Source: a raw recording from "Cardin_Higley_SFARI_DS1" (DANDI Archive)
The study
MeCP2 regulates gene expression; its loss causes Rett syndrome and its excess MECP2 duplication syndrome. The authors imaged the neocortex of awake, head-fixed control, MeCP2 knock-down and MeCP2 overexpression mice to compare large-scale activity.

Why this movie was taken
It is one of many recordings for that comparison, not chosen for its content and possibly uneventful. Female mouse 115, CRISPR MeCP2 knock-down; no stimulus listed. Dorsal neocortex, both hemispheres from above (possibly rotated or mirrored). GCaMP brightens with neural activity; each pixel pools many cells; the authors corrected for blood flow. Left: fluorescence. Right: dF/F against each pixel's clip mean, -4.1% (black) to +8.5% (white), smoothed, dim and noisy pixels damped. Midline and rear-vein changes are likely residual blood signal; mottling is noise. 200 frames, 0 to 59.7 s, about 0.3 s apart, each averaging 3 raw frames (10 per s); every 4th image line used, enlarged. A 60 s excerpt; motion and bleaching not corrected by the movie's makers; no spatial scale. Wheel speed (2 s means): 0 until 36 s, 24 cm/s at 36-38 s, 3 at 38-40 s, 0 at 40-46 s, 10-16 at 46-56 s, then 1 and 0. Face movement was higher at 36-40 and 46-58 s.

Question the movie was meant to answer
How does fluorescence across the two hemispheres vary over the minute, where, and does it relate to running or face movement?

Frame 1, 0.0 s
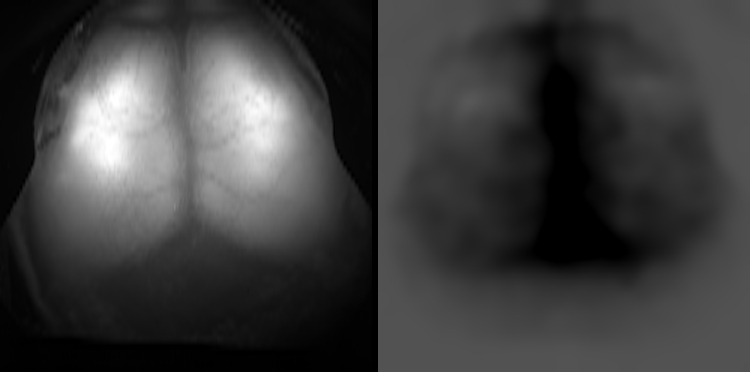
The dorsal neocortex of an awake mouse is seen from above: two hemispheres separated by the midline, where the large superior sagittal sinus runs, with pial vessels crossing their surface. When neurons fire, calcium enters them and binds GCaMP, so each patch of fluorescence pools the activity of many cells and their processes. Excitatory networks linked within each hemisphere and across the corpus callosum, together with thalamic and neuromodulatory input, usually make such activity broad and roughly mirror-symmetric, and in other mice it often rises with running and arousal. MeCP2 shapes neuronal gene expression and synaptic function, so its knock-down could alter this coordination, though one animal without a control cannot show that.

The mouse is sitting still, and the cortex is in a low-signal state: middle and rear cortex of both hemispheres lies about 2-3% below its average for the minute, while a frontolateral patch on each side is within about 1% of the mean. That rough bilateral match fits shared quiet-state activity. The bright frontolateral regions in raw fluorescence probably reflect indicator expression and illumination rather than strong firing, since dF/F there is not raised. The deepest deficit, along the midline and widening at the rear, follows the large veins and is more likely blood volume or oxygenation than silenced neurons.

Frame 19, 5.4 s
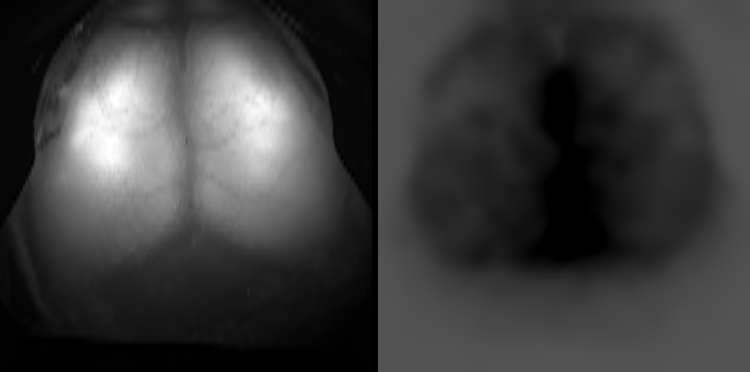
The resting cortex is not silent: both hemispheres wax and wane together while the wheel is still. Within the first 0.6 s fluorescence sinks across nearly all of the cortex to about 3% below its average. It recovers slightly by 1.2 s, dips again to about 2.5% below by 1.8 s, and rises by 2.7 s, most strongly in a frontolateral band on each side that comes within about 0.5% of its average. It then declines again by 5.4 s, with the rear staying lower than the frontolateral band. Swings of a second or two that are roughly mirrored fit spontaneous synchronised activity, probably carried by callosal connections and shared thalamic or neuromodulatory drive. The frontolateral band may include motor and somatosensory cortex, but no map confirms that. In other awake mice anterior lateral frontal cortex is the region whose activity varies most at rest (PMC10592480), which would fit.

The midline venous deficit narrows at 2.7-3.6 s and widens again as the hemispheres dim. This parallel change means that residual blood signal could contribute to the hemispheric swing, although the stronger frontolateral recovery away from the sinus favours a neural component. Raw fluorescence barely changes, as expected for swings of a few percent.

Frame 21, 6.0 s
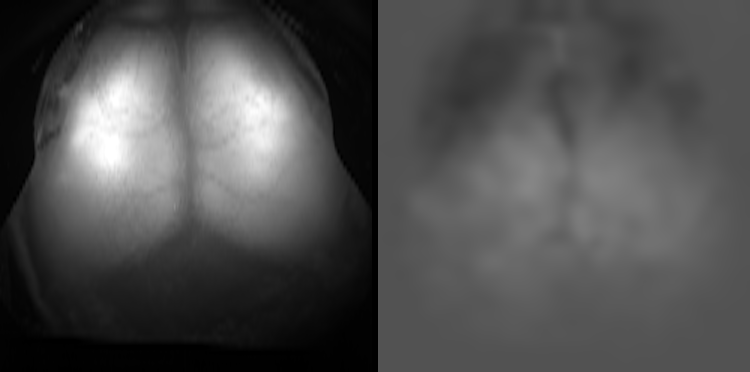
The resting cortex swings quickly from its low state into a rise centred on the middle and rear of both hemispheres. By 5.7 s most of the cortex has climbed from about 2-3% below its average to near it, and by 6.0 s medial and posterior cortex on both sides is roughly 1-2% above, while the frontolateral areas stay at or about 1% below. This reverses the earlier frontal-strong recovery, so spontaneous activity may be recruiting different networks from one swing to the next. With the wheel still, locomotion does not explain it. Near-mirror symmetry suggests shared callosal, thalamic or neuromodulatory drive, and the active zone may include retrosplenial, parietal and visual cortex, though no map confirms that.

GCaMP can rise within 0.3 s, whereas blood oxygenation in other mice lags GCaMP by roughly 0.6-1.5 s (PMC5648115). However, the midline deficit also collapses by 5.7 s and becomes a small excess at 6.0 s, unusually fast for slow venous filling, so light spreading from active cortex or imperfect blood correction may contribute to the shared jump. The surface vessels do not shift measurably sideways, so lateral brain movement is unlikely to be the cause. The front-rear contrast is harder to explain by any of these.

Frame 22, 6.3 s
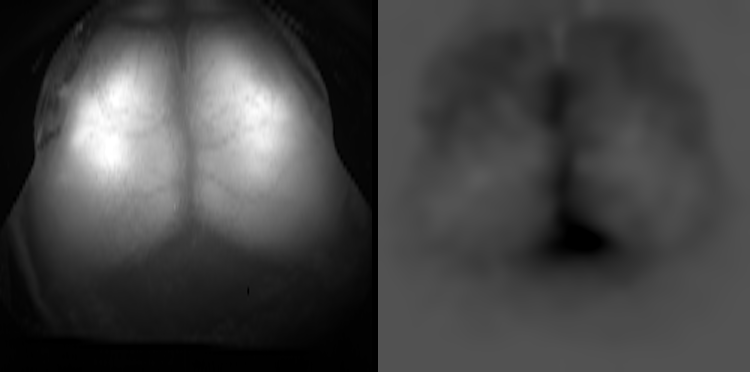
The medial and posterior rise starts to decay at once, but not completely. Within 0.3 s, middle and rear cortex falls from about 1-2% above its average to between average and about 1% below, while the frontolateral areas remain about 1% below, so the front-rear contrast weakens. Measured from the low state at 5.4 s, these areas still hold roughly 40-60% of what they gained. The mouse is still not running. A short synchronised volley followed by reduced firing would leave this kind of remainder, because GCaMP usually takes a few hundred milliseconds to release its calcium.

The veins behave differently. The sinus loses about two thirds of its rise and the rear confluence nearly all of it, returning to about 4% below average, so the deficit reappears there faster than the cortex dims. That is too abrupt for vessels to have filled slowly with blood, and the surface vessels stay in place, so a failure of the blood correction or a pressure change in the veins is more likely than sideways brain movement. Cortex and veins parting company in one step suggests that the cortical remainder is partly neural.

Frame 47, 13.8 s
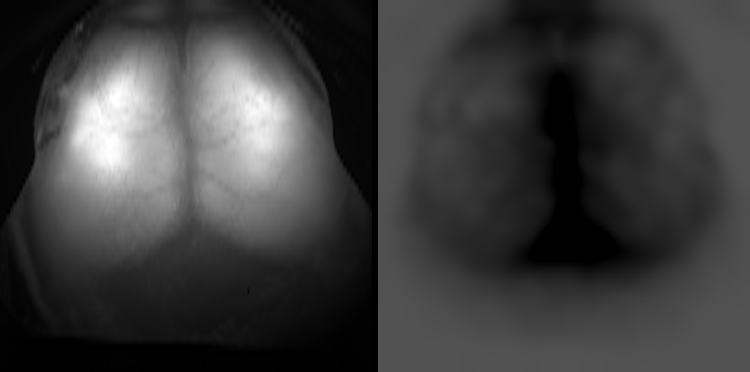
The cortex rises once more and then sinks into a deeper, longer low state, all while the mouse sits still. At 7.5 s the middle and rear of both hemispheres stand about 1% above their average, with a focus near 3% in the middle of one hemisphere where the opposite side reaches only about 1%. By 8.7 s this has gone, and by 10.2 s middle and rear cortex is 2-3% below average. It partly recovers by 12.6 s and dims again by 13.8 s, while frontolateral cortex stays nearer its mean.

A shared drop in excitatory drive, perhaps with low arousal, could produce this broad bilateral decline. However, the venous deficit nearly vanishes at 7.5 s, is widest at about 10 s, narrows at 12.6 s and widens again, in step with the hemispheres. This makes a sizeable residual blood contribution likely. The one-sided focus fits a shared blood change less well and may be a brief local burst. Sideways movement is a poor explanation for it, because the surface vessels stay in register and a shift too small to see would change this area by only a fraction of a percent.

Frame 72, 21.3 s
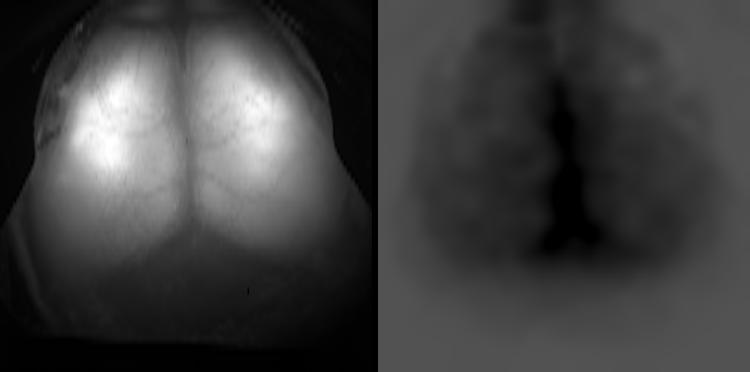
The resting cortex sinks to a deep low, springs back, and then declines, twice over, all without running. At 15.0 s both hemispheres are roughly 2-3% below their average, now including the frontolateral areas that earlier stayed nearer their mean. From 17.1 to 17.7 s middle cortex climbs from about 2% below to about 0.5-1% above, rear cortex returns to about average, and frontal cortex lags. This rise is lost again by about 18.3 s. A second, gentler recovery leaves the hemispheres nearly even at 18.9-19.5 s, and by 21.3 s they are again about 2% down.

The quick rise resembles the one at 6.0 s: middle and rear areas lead, and the change takes well under a second, which suits a synchronised burst read out by GCaMP better than slow vessel-diameter oscillation (vasomotion). The slower decline to 15.0 s could be arousal, shared excitatory drive or blood. The veins follow both: their deficit is wide at 15.0 s, shrinks at 17.4-17.7 s, deepens again by 18.3 s and shrinks again by 19.5 s, so residual blood signal may inflate each swing. A thin raised rim along one frontal edge at 18.9-19.8 s lies over vessels or margin tissue; the vessel pattern itself does not move. The frontal lag is the best hint of regional neural activity, but it is modest.

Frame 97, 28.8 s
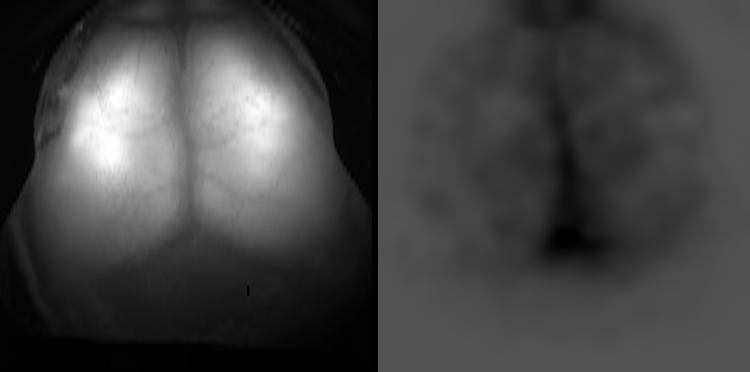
The resting cortex recovers from its low state in a series of short swings and then drops sharply, again without running. Both hemispheres jump from about 2% below average to about 0.5% below at 22.2 s, sink back to 2% below by 23.1 s, and reach near-average peaks at 24.0 and 25.2 s, with middle cortex leading and frontal cortex behind. After 26.4 s they fall within 0.6 s to about 3% below at 27.0 s, one of the two deepest lows so far, and climb steadily to about 1% below by 28.8 s.

Repeated brief rises with a middle-and-rear lead fit spontaneous synchronised events, and the fall fits a pause in shared excitatory drive. However, the 27.0 s trough spans all of both hemispheres, frontal centres included, and is deepest over the midline sinus and rear confluence, so uncorrected blood probably adds to it. Low points in this resting period come at uneven intervals, and slow power is spread over roughly 5-15 s without one period, so the swings give little support for a regular vasomotion cycle. The repeated frontal lag remains the main regional hint of neural activity.

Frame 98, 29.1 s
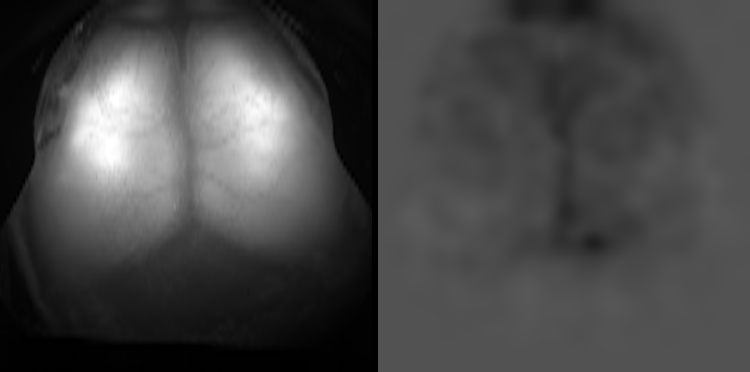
The resting cortex continues its recovery from the low at 27.0 s, with the largest change over the large veins. In 0.3 s the deficit at the rear confluence, about 4% deep, shrinks to about 1-2%, leaving a small low spot of about 2-3% off the midline, probably over one transverse sinus. The midline sinus deficit also narrows and weakens. Middle and rear cortex of both hemispheres rises by about 0.6-1% and now lies between average and 1% below, while frontal cortex does not change and so lags again. The wheel is still.

A broad, weak return of excitatory activity could lift the middle and rear of both hemispheres, but the veins change more than the cortex does. Venous drainage or a change in vessel diameter is unlikely to be this quick. Breathing or heartbeat could instead pulse the sinuses, and at 10 raw frames per second the heartbeat would be undersampled and could look slow, although nothing here records either rhythm.

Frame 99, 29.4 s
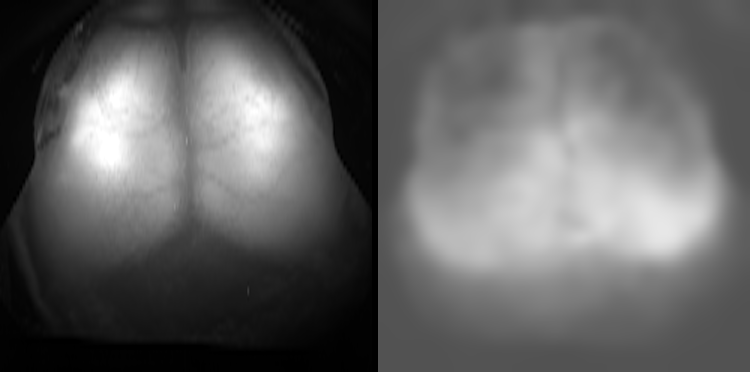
The resting cortex bursts into its strongest rise so far, largest at the rear of both hemispheres. Within 0.3 s, middle cortex climbs from about 0.7% below its average to about 4-5% above and posterior cortex to about 4.5-6.5%, peaking near 7% posterolaterally on one side, while frontolateral cortex reaches only about 1.5%. A synchronised volley, probably shared through thalamic or neuromodulatory input and callosal links, could load GCaMP this fast. The posterolateral peak may include visual cortex. The wheel is still, running starts several seconds later and face movement is low over these two seconds, so neither explains the rise; an unrecorded startle or twitch of the body could, since in other mice these briefly activate broad sensory cortex (PMC10592480).

Local blood responses are too slow for this jump. However, the midline deficit is also swamped, by about 6%, and signal spreads behind the cortex and around its margins, so scattered light or imperfect blood correction may contribute. The surface vessels do not shift sideways, and a uniform change of illumination should also lift frontal cortex fully, which rises far less. This stronger return of the 6.0 s front-rear pattern makes posterior recruitment more plausible in both.

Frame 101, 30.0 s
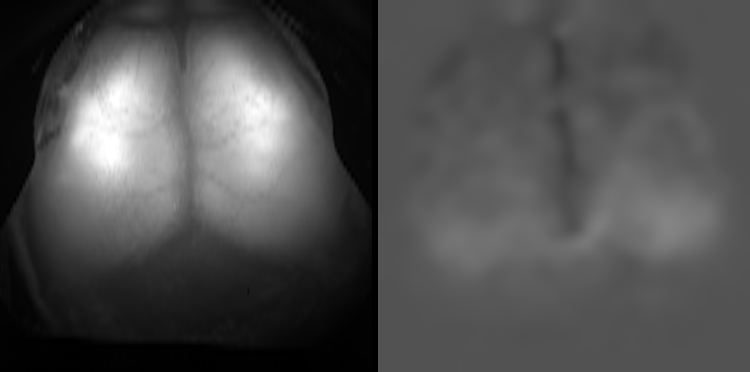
The burst decays over about 0.6 s, lasting longest in the posterolateral cortex of both hemispheres. The stronger side falls from a peak near 7% to about 5% and then 2-3%, and its partner from about 5% to 3-4% and then 1-2%, while frontal cortex returns to its average and middle cortex to about 1% above. The signal halves in about 0.35 s in most middle and rear cortex and in about 0.45 s on the stronger posterolateral side. This graded fall fits GCaMP releasing calcium after a synchronised volley ends, with the paired posterolateral areas, possibly visual cortex, either recruited most strongly or active slightly longer. The mouse is still not running.

The extra signal behind the cortex and over the midline mostly disappears within the first 0.3 s, proportionally faster than the cortical signal. By 30.0 s the front of the sinus is again about 1% below average, but the rear confluence is already about 1% above. Light scattered from active cortex should fade in step with it, so a fast venous or blood-correction component probably added to the peak. The slower, bilateral posterolateral remainder is the best evidence so far for regional neural activity.

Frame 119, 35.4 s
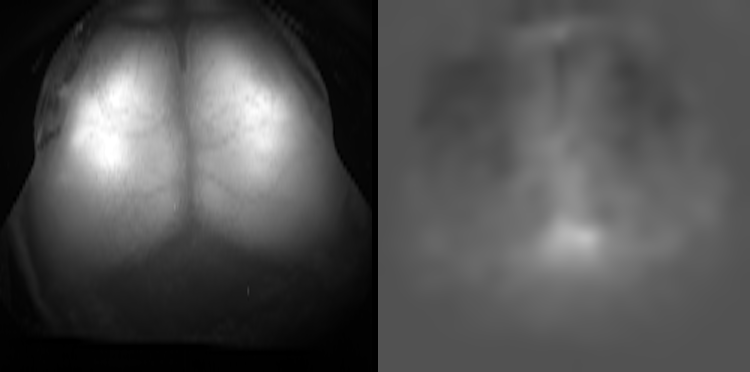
The burst is over, but the resting cortex does not go back to its earlier low: both hemispheres settle about 1.5-2% higher than in the preceding ten seconds, near their average for the minute, while the mouse stays still. A lasting step in arousal could raise tonic activity like this. The large veins step up too, from a deficit to a sustained excess. The rear confluence is already rising at 30.3 s, reaches about 3.4% by 30.6 s and 4% by 31.8 s, branches along the likely transverse sinuses and up part of the midline, and stays 2.4-4.6% up to 35.4 s. Arriving about 1 s after the volley, it fits a delayed blood response: active neurons dilate nearby arterioles, and fresher blood reaches the draining veins. Lasting five seconds, it is too long for one brief volley alone, and because cortex and veins moved together, residual blood signal may explain part of the cortical step. A raised rim around both hemispheres, clearest at 31-32 s, suggests imperfect blood correction near vessels and margins.

At 35.4 s a new contrast appears: frontolateral cortex on both sides drops to about 0.5-1% below average, while medial cortex rises to about 1.5% and the confluence to nearly 5%. The mouse is not yet running, but the wheel turns in the next two-second bin, so rising arousal before movement is possible. Medial neurons may be involved, although their rise merges with the venous signal.

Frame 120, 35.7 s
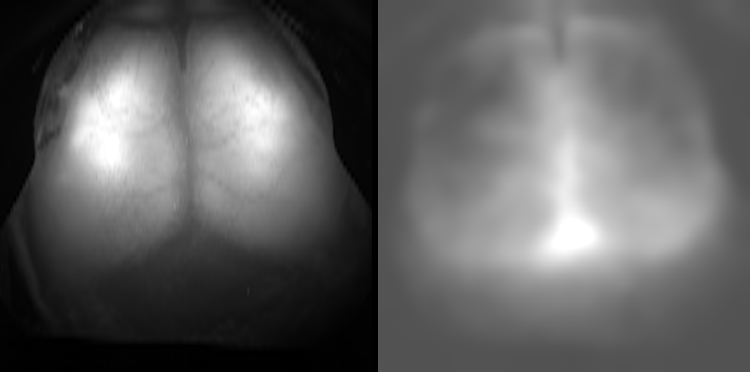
Just before running is recorded, the cortex rises abruptly in both hemispheres, strongest toward the rear and midline. Within 0.3 s, rear cortex beside the midline climbs from about 1.5% above its average to about 4-5%, posterolateral cortex from about 1% to peaks of 5% on one side and 4% on the other, while frontolateral areas reach only about 1%. In other mice, cholinergic and noradrenergic axons in cortex become active before walking starts (PMC10238096), so neurons here may be responding to the same shift in state. The posterior bias repeats the 29.4 s burst, when no running followed for several seconds, so this pattern is not specific to running.

The largest change over any structure is nevertheless venous: the confluence jumps from about 5% to at least 8.5%, and the midline sinus to about 6-7%. Local neurovascular dilation is too slow for that step. In mice carrying a calcium-insensitive fluorophore, apparent fluorescence also rises by about 1% at locomotion onset as surface vessels constrict (PMC12119086), and bracing before a run could change venous pressure. No sideways brain shift is visible, so part of the rise is probably vascular and the rest, several percent in size, neural.

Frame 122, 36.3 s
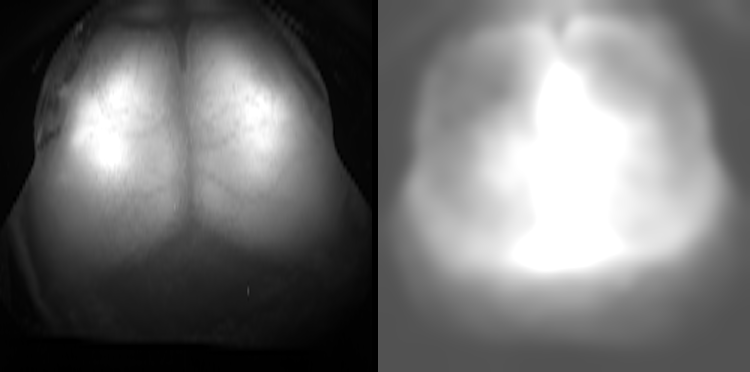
As running begins, cortical activity probably surges across both hemispheres to its highest level so far. Over 0.6 s, medial cortex beside the sinus climbs from about 4-5% above its average to at least 8.5%, the display limit, in a zone that widens at each step. Paired areas midway along the hemispheres rise from about 3-4% to 7-8% and extend this zone sideways; rear cortex reaches 7-8%, posterolateral cortex about 5-7%, and frontolateral cortex only 3% on one side and 5% on the other. In other mice, locomotion strongly activates forepaw and hindpaw cortex, transiently activates visual cortex at its onset and adds little in lateral frontal cortex (PMC10592480), which matches this layout, though no map confirms the areas here. Arousal-linked cholinergic and noradrenergic input, motor commands and limb feedback could all drive it. The two-second wheel average cannot show which came first.

The sustained climb and the paired areas away from the sinus support neural recruitment and separate this from the posterolateral burst at 29.4 s. However, the sinus rises too, and saturation hides its border with cortex, so vascular signal and scattered light probably inflate the medial part; the surface vessels do not shift measurably.

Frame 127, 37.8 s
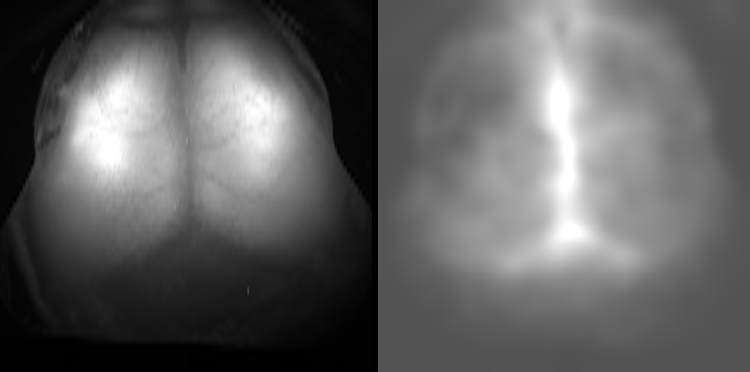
The cortical surge roughly halves within 1.5 s, although the wheel averages 24 cm/s over this bin, so its peak marks the start of the running episode better than its whole duration. As the medial excess shrinks toward the sinus by 36.9 s, a paired area midway along the hemispheres stands out at about 6%, with rear cortex near 5%; both fade to about 3.5-4% by 37.8 s. Frontolateral cortex falls to about 1% on one side and 2-3% on the other. The paired areas, perhaps limb sensorimotor cortex, probably received a synchronised arousal, motor or limb-feedback volley, and the graded fall fits reduced firing and calcium leaving GCaMP.

The large veins behave differently: the sinus stays at the display limit to 37.5 s, its rear widening again from 36.9 to 37.2 s while cortex fades, then thins by 37.8 s to reveal the confluence and transverse branches. Blood probably sustains this. The paired areas, which stay separate from the sinus, are therefore stronger evidence of neural activity than the saturated medial zone.

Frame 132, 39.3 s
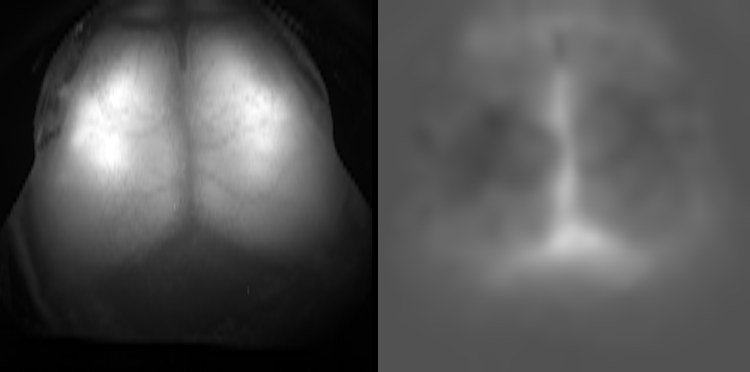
As running gives way to near-stillness, the cortex loses its remaining run-linked excess, but not evenly. Middle and rear cortex holds at about 3.5-4.5% to 38.1 s. One hemisphere then keeps or regains signal while the other fades: its posterolateral cortex climbs from about 2% at 37.8 s to 3.5% at 38.7 s, and its rear stays near 4.5%, while the partner areas fall to about 1.5% and 3%. This lopsided activity, possibly including visual cortex, may be local, because a shared blood change should be more symmetric and the vessels do not shift sideways.

By 39.3 s, middle-lateral areas have fallen to about their average, dipping about 0.5% below it on one side, while frontal cortex sits about 1% above, reversing the earlier frontal lag. This brings the middle-lateral areas back to where they stood at rest before the run, so lost limb feedback or arousal is enough to explain it and no special silencing is needed.

The sinus loses part of its excess, sooner in front than at the rear: the confluence rebounds to the display limit at 38.1 s and is still about 5.5% up at 39.3 s. That lag behind cortex supports a venous origin. Facial movement remains high, so it alone does not sustain the surge.

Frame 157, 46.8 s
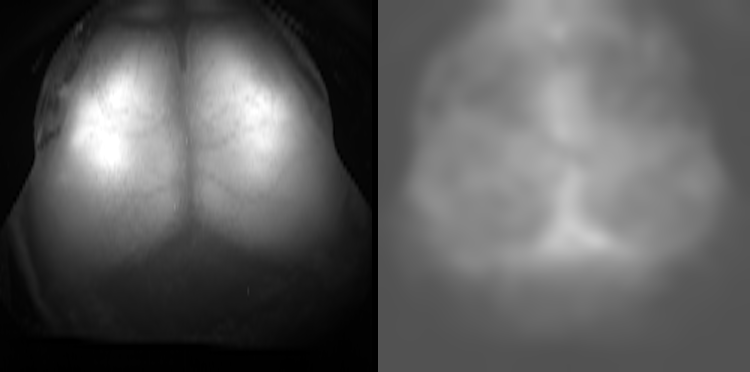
The resting cortex returns to the near-average level it held before the first run, then rises again across both hemispheres as running resumes. While the wheel is still, it fluctuates by about 1%: middle-lateral cortex lies about 1% below average at 40.5 and 44.4 s, with small bilateral rises to about 1% above at 41.7 and 45.0 s. Brief changes in shared excitatory drive or residual blood signal could cause these. The low middle-lateral values are not a new suppression. Areas that rise most during running must sit lowest at rest when each is measured against its own average, and these stood equally low before the first run.

By 46.8 s middle and rear cortex is about 3% up on both sides, frontolateral cortex about 2%. Arousal input, motor commands and limb feedback probably contribute, as at the first run, and face movement rises in this period too. The rise is so far smaller than at 36.3 s. The brighter front midline and tissue outside cortex suggest that scattered light or blood adds to it.

The confluence stays roughly 3-5% up throughout the rest, and the sinus about 2%. With the cortex also above its level of the first half minute, a lasting shift in venous state and arousal since about 30 s fits better than a brief response to each burst.

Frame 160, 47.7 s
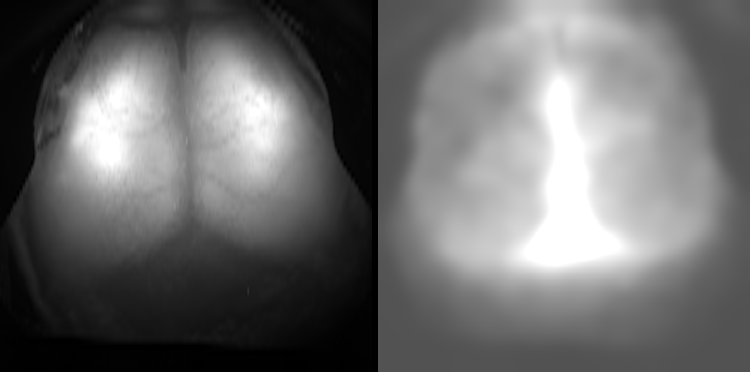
With the mouse running again, cortical activity probably keeps building across both hemispheres, so the 46.8 s rise was an early stage. Middle and rear cortex climbs from about 3% above its average to about 4.5-5% by 47.1 s. The middle then nearly levels off at about 5%, while the rear climbs on to about 6% by 47.7 s. Paired areas midway along the hemispheres stand out at 47.1-47.4 s, and frontolateral cortex reaches about 3-4%. These areas resemble those of the first run, which supports recruitment of the same network, perhaps limb sensorimotor cortex, by arousal input, motor commands and limb feedback.

The sinus and confluence follow a different course: the rear reaches the display limit within 0.3 s, narrows slightly at 47.4 s, then widens sharply at 47.7 s while lateral cortex rises by less than 1%. Venous pressure or vessel tone during running probably contributes, because neurovascular dilation is too slow for the first step and no sideways brain shift is visible. Spillover from this signal makes the medial and rear part of the cortical rise untrustworthy.

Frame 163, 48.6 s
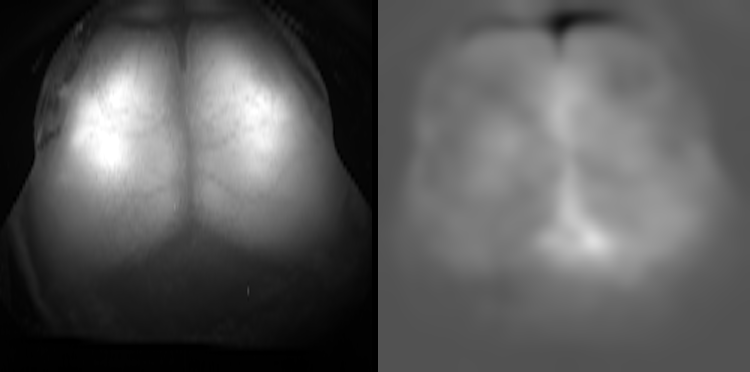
Cortical activity probably eases in both hemispheres although the mouse keeps running, at roughly 10-16 cm/s. Middle and rear cortex falls from 5-6% above its average to about 3.5-4% by 48.3 s and 2-3.5% by 48.6 s, while frontolateral cortex drops to under 2%. It still stands well above its level at rest. Waning arousal input or recruited inhibition could lower it, and the graded fall suits calcium leaving GCaMP. Patches midway along both hemispheres still reach about 3.5% at their centres, perhaps limb sensorimotor cortex still receiving feedback.

The sinus loses its excess faster than cortex, leaving about 5-6% at the confluence. This differs from the first run, when veins outlasted cortex, so a delayed blood response cannot be the whole explanation. In the last 0.3 s a deficit of about 3% opens at the front midline and spreads along the frontal edge. The surface vessels do not shift sideways with it, so sudden filling or a pressure change in the frontal veins is more likely than lateral brain movement. A change in height or focus would not show this way and could still matter.

